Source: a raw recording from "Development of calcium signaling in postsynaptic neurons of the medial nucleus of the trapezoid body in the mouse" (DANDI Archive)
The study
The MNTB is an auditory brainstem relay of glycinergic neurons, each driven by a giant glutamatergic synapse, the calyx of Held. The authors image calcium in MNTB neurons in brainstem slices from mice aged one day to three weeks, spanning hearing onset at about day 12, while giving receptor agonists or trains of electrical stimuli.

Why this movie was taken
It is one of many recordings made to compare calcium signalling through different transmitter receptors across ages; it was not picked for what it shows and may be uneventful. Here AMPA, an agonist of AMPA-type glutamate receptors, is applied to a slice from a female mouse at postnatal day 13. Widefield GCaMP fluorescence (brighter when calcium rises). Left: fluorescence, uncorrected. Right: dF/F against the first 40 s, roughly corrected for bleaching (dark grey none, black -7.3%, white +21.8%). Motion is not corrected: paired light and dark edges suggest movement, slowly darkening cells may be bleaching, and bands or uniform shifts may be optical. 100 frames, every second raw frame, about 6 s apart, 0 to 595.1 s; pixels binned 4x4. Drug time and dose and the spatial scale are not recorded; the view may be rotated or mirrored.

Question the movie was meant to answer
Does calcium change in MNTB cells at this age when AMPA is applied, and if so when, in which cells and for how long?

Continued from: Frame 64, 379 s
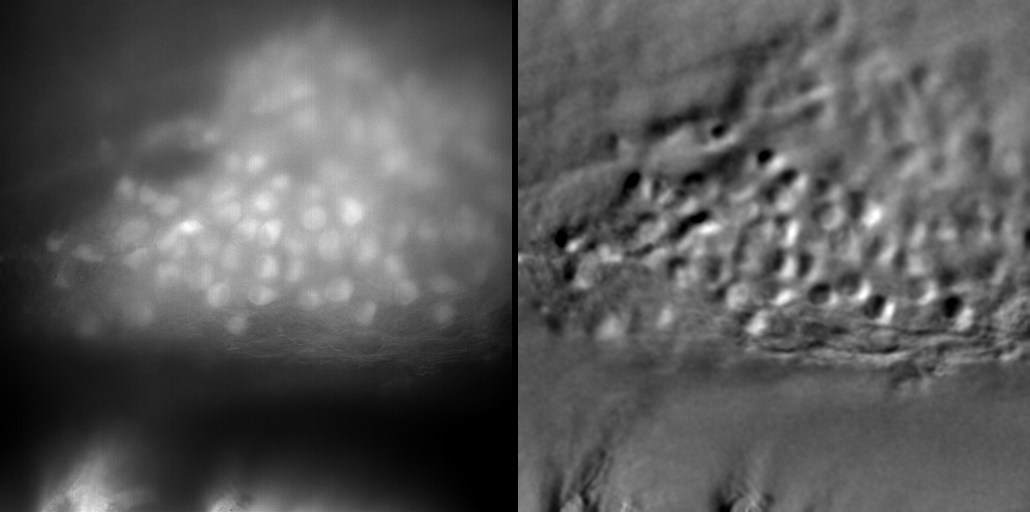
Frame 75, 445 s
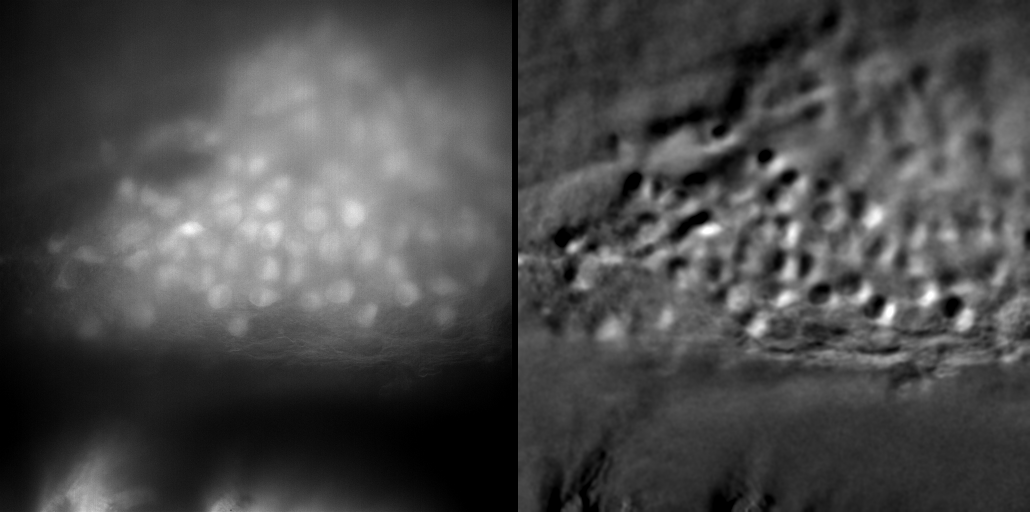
The long calcium response of the MNTB neurons is now nearly over. From 379 to 445 s the responders fall from about 1.6% above their starting level to about 1% below it, while silent neurons on the opposite side hardly change. The remaining gap between the two groups is small enough for unequal bleaching to explain much of it, so most cells are probably close to resting calcium, about five minutes after the first rise.

The decline is shared and smooth, as expected if calcium entry has largely stopped and pumps and exchangers have cleared what was left, but drug washout and lasting desensitization remain equally possible reasons.

One soma near the fibre border stands out slightly more by 445 s. It gains only 2 to 3% against its surroundings, gradually since about 410 s, whereas AMPA responders filled within 6 to 12 s. The slice has crept more than half a soma diameter by now, so a slow shift in focus is a likelier cause than a burst of firing. The dimming at 403 s, its partial recovery and the step at 445 s all extend into the cell-free area, so they are optical.

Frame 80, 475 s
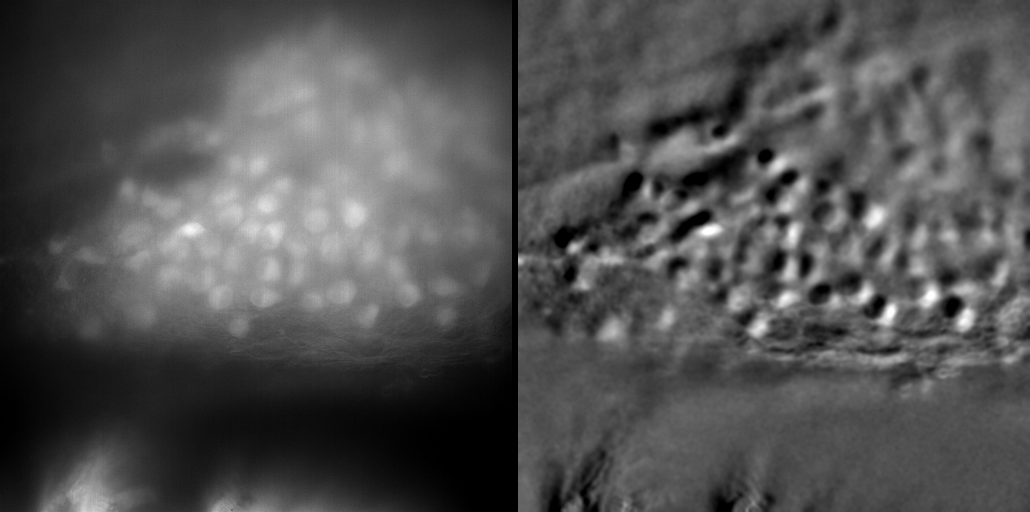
The MNTB neurons show no new calcium response from 445 to 475 s. Responders and silent neurons lose brightness slowly and in near parallel, by about 1 to 1.6%, which points mainly to bleaching and gradual defocus with little calcium left to clear. The soma near the fibre border that had been standing out slightly more recruits no neighbour and slips back a little, as slowly as it came, so a change in focus remains its best explanation.

The stray-light background recovers in one step by 451 s, mostly in the cell-free area, so it does not report renewed activity. The slice keeps creeping, and the rims deepen with it.

The population shows no repeated calcium waves and no progressive loading. After one long episode most neurons have probably returned close to resting calcium, whether AMPA has washed out or its receptors remain desensitized.

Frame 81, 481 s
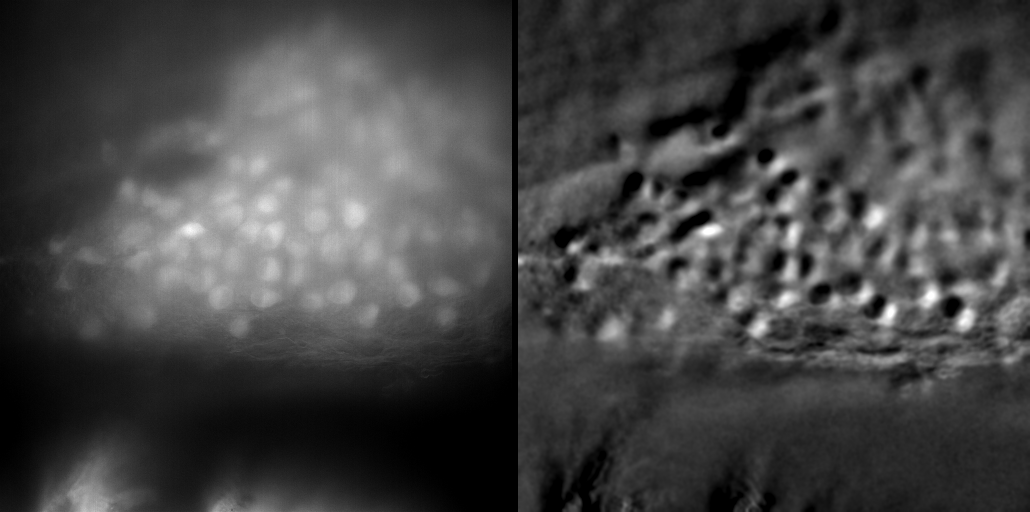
The MNTB neurons show no visible calcium change between 475 and 481 s: no soma fills, fades or recruits a neighbour. The whole field dims in one step, most strongly in the cell-free area beyond the slice, while the somata barely change. The loss is therefore stray light again, and no calcium has been pumped out of the cells.

With less background light, the somata near the fibre border stand out slightly more although none has gained calcium.

The neurons are probably near resting calcium, with extrusion matching any small entry. Nothing here shows whether AMPA remains in the bath; a weak sustained effect could still hide beneath the background fluctuation, the bleaching and the continuing creep of the slice.

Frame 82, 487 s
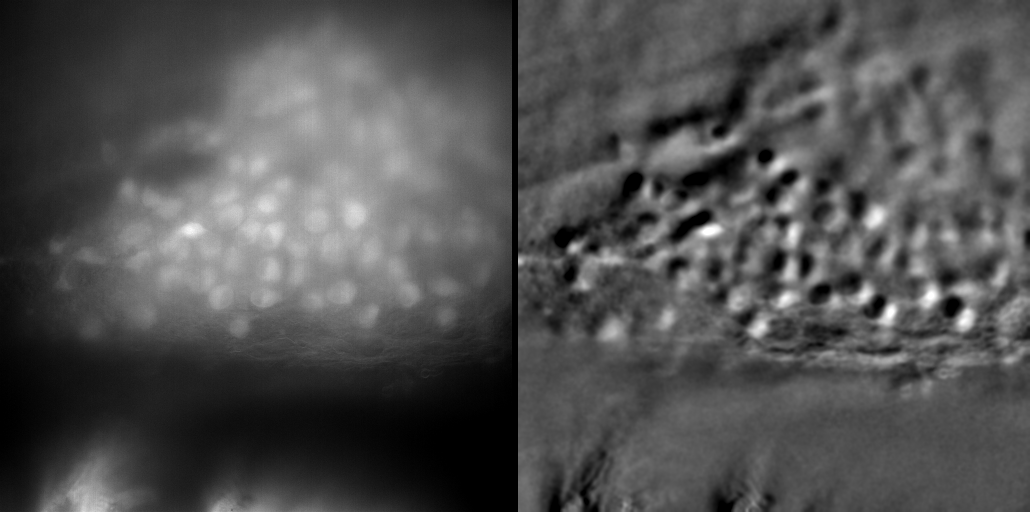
The MNTB neurons do not visibly change their calcium between 481 and 487 s: no soma fills, fades or recruits a neighbour. The stray light lost at 481 s returns in a single step, most strongly in the cell-free area beyond the slice, where there are no neurons to respond, so it does not report AMPA-driven calcium entry.

The somata near the fibre border keep their shape while the background around them lifts, and none shows a transient over these 6 s. This fits cells close to resting calcium in a slice that is still creeping. More than five minutes after the first cells rose, the population shows no second episode, whether because AMPA has washed out, its receptors stay desensitized, or potassium conductance holds the cells below the threshold for visible calcium entry.

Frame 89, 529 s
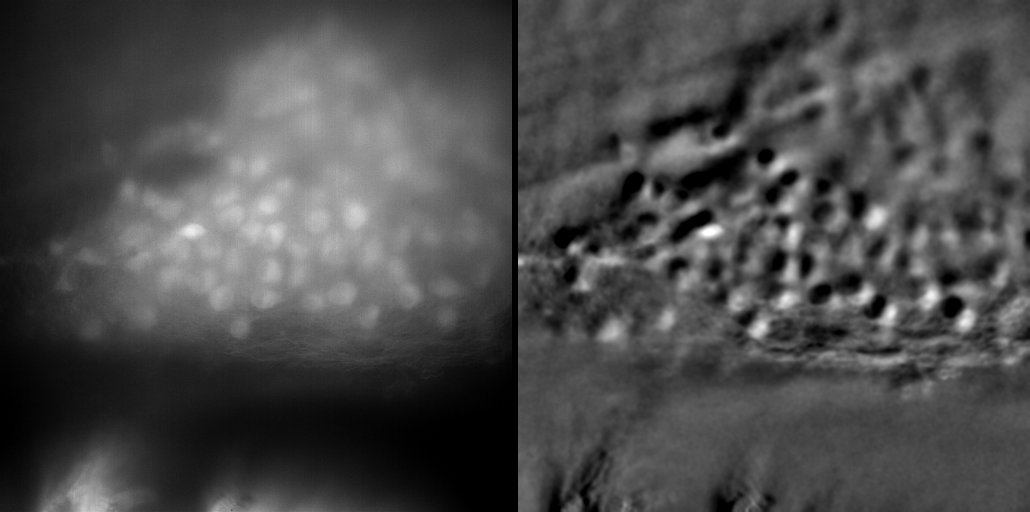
The MNTB neurons show no new calcium response from 487 to 529 s: no soma fills suddenly or recruits a neighbour. Instead the whole nucleus fades, the silent neurons by about 3.4% and the former responders by about 2%. Because cells that never responded lose most, bleaching and growing defocus explain the fade better than calcium falling below rest.

The brief dimming at 493 s that reverses by 499 s is strongest in the cell-free area beyond the slice, so it is stray light.

The large central soma fades with the others, and the dark patches beside the fibre-border somata deepen as the slice moves further from its starting position. With no progressive loading or visible swelling of the somata, the neurons have probably kept control of their calcium after the long AMPA-associated episode, but a small remaining elevation could no longer be seen against this fading.

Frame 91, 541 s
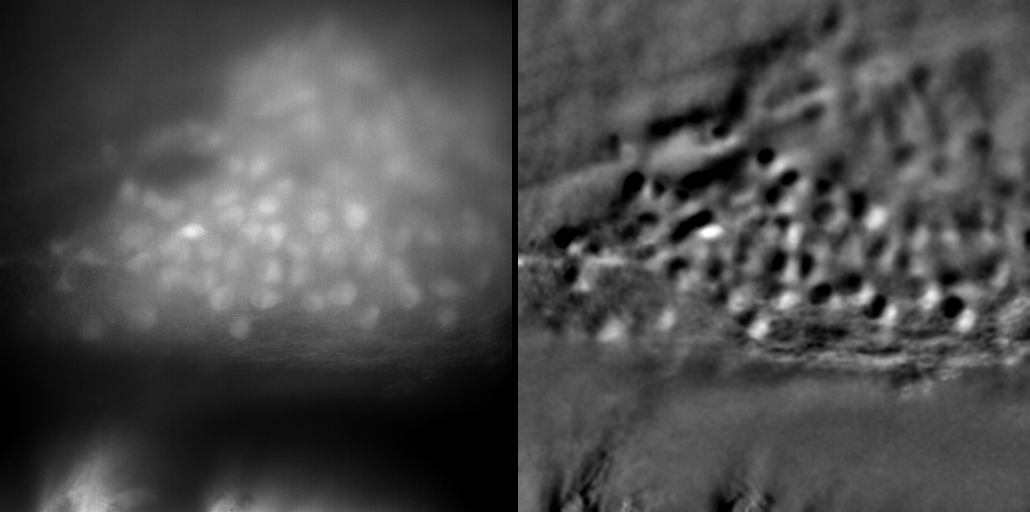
The MNTB neurons show no visible calcium change between 529 and 541 s: no soma fills, fades suddenly or recruits a neighbour. At 535 s the field dims, and by 541 s it has recovered, with the cell-free area beyond the slice following the same course, so this is another stray-light flicker and not calcium leaving and re-entering the cells.

The former responders come out of the flicker at the level they had before, while silent neurons keep fading slightly. The slice is still creeping, so the rims go on deepening and would mask any small sustained calcium entry.

The population has probably settled near resting calcium after one long episode. This silence is compatible with AMPA washout or with lasting receptor desensitization, and the movie cannot say which.

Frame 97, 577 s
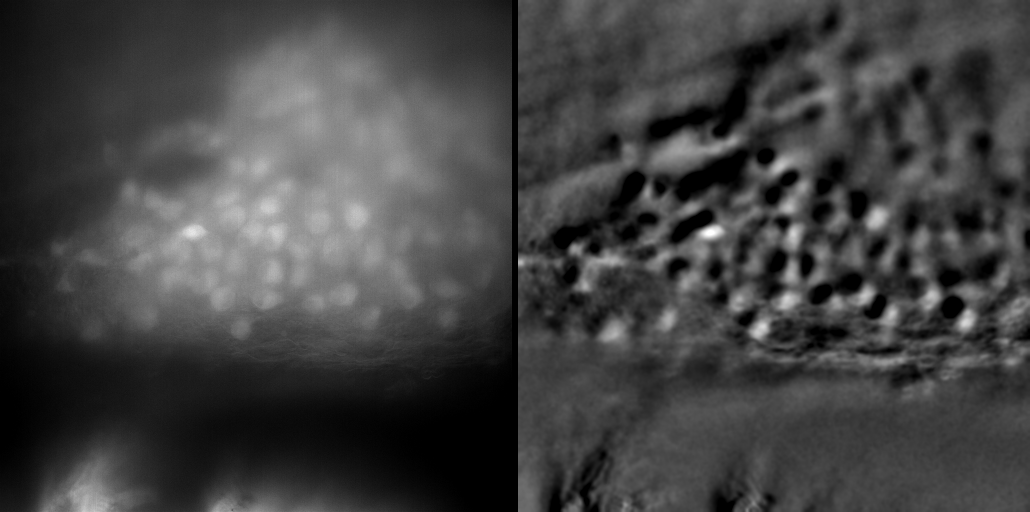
The MNTB neurons show no new calcium response from 541 to 577 s: no soma fills or recruits a neighbour. The whole nucleus keeps fading, and the silent neurons on the opposite side fade most, by about 4% compared with 2.7% in the former responders. The darker look of the somata and neuropil on that side is therefore more likely bleaching and defocus than calcium falling below rest.

The slice continues to creep, by now about three quarters of a soma diameter from its starting position, and the somata are blurrier than during the response. Both deepen the dark patches and would hide any small, steady calcium entry.

With no second episode and no progressive loading, the neurons are probably keeping calcium near rest through extrusion and buffering, whether AMPA has gone or its receptors remain desensitized.

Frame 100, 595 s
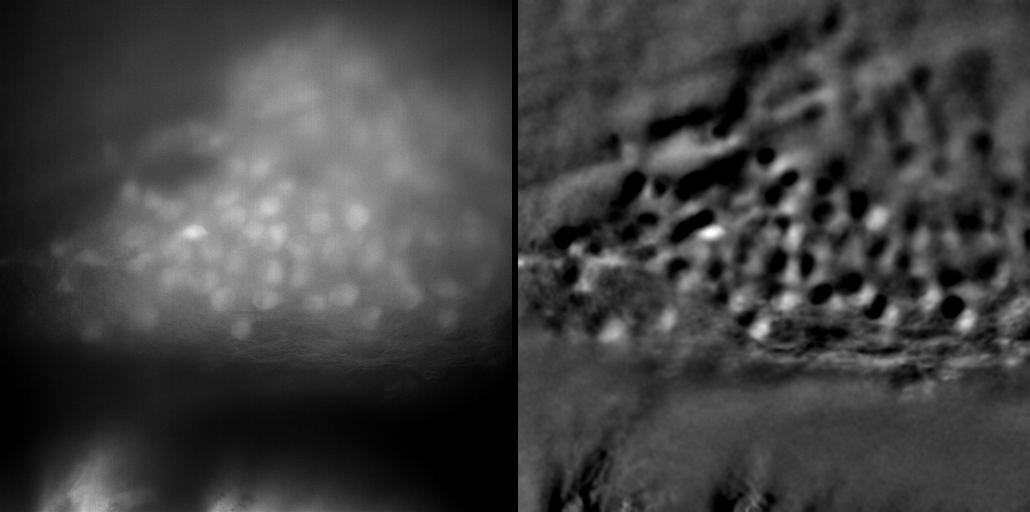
The MNTB neurons end the recording without a new calcium response: from 577 to 595 s no soma fills or recruits a neighbour, and the cells only dim slightly as bleaching, blur and the creep of the slice continue. Former responders and silent neurons dim together.

For the question asked, this movie supports one long calcium episode. It began in blurred cells at the nuclear edge by about 156 s and in focused somata from 168 s, and it was brightest at 204 s, when about three quarters of the followed somata had risen. Most responders then stayed raised on a plateau until about 295 s and declined slowly, nearing their starting level by about 415 to 445 s. Some neurons never clearly responded. Earlier descriptions of emptied or half-bright somata during this time mostly reflect the moving slice.

AMPA is the probable cause, but without the dosing time that stays an inference. The long plateau suggests that calcium entry persisted despite receptor desensitization, and the slow decline could reflect washout, further desensitization or recovery from depolarization. Bleaching and defocus prevent proof that every cell returned exactly to rest.

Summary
Each MNTB principal neuron normally fires when glutamate from its calyx of Held opens AMPA receptors, then releases glycine. Applied AMPA bypasses the calyx. Depolarization can bring in calcium through voltage-gated channels, and in other work MNTB synaptic AMPA receptors are calcium-permeable through development [PMC6961283], so some may enter directly. Pumps, exchangers and buffers then restore rest.

The neurons stayed quiet until about 150 s. Blurred cells at the nuclear edge rose by 156 s and a focused soma at 168 s; about twenty somata were bright by 192 s. The response was brightest at 204 s, with responders about 10% above their starting level. It did not end by 234 to 277 s, as the rims suggested: followed as they moved, responders stayed on a plateau until about 295 s and then declined over minutes. No second episode followed.

The slice never settled. It crept on to the end, by about four fifths of a soma diameter, and the cells blurred and bleached, which produced the dark and bright patches of the late frames.

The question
Yes: calcium rises in most of the MNTB neurons that can be followed at this age, from about 150 to 156 s. About three quarters rise by more than 4% at 204 s, the clearest frame, toward the tapered end, in the centre and near the fibre border. Several neurons on the opposite side stay nearly silent.

The responders' margin over the silent cells is 7 to 8% from 204 to 277 s, about half that near 400 s, and by 445 s too small to separate from unequal bleaching. The response thus lasts roughly four to five minutes; its end is uncertain.

AMPA probably caused it. The dosing time is missing, but three other AMPA recordings of the set also show cells brightening at about 155 to 210 s, while a DHPG recording from the same mouse shows no comparable rise then.

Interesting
1. Responders and silent cells are spatially separated, and some silent somata are in good focus, so blur alone does not explain it. The MNTB has a tonotopic axis [PMC5304411], with Kv3 channels graded along it [PMC3305353]; cell health or drug access could differ too. Confidence is low. Map orientation, reverse the perfusion and record AMPA currents across the axis.

2. Calcium stayed raised for minutes although AMPA desensitizes its receptors. Individual cells differed: the tip cell and first responder fell early, while some central cells kept climbing to about 260 s. I am fairly sure of the plateau, not of its cause. Use timed puffs and washout, calcium-channel blockers, a blocker of GluA2-lacking receptors and cyclothiazide.

3. The slice shifted by 150 s, partly returned by 174 s, then crept to the end. A slow net drift also occurs in the DHPG recording and in another AMPA recording from this mouse, so it need not be AMPA-driven swelling. Compare vehicle exchange with AMPA, using a calcium-insensitive marker and focal stacks.

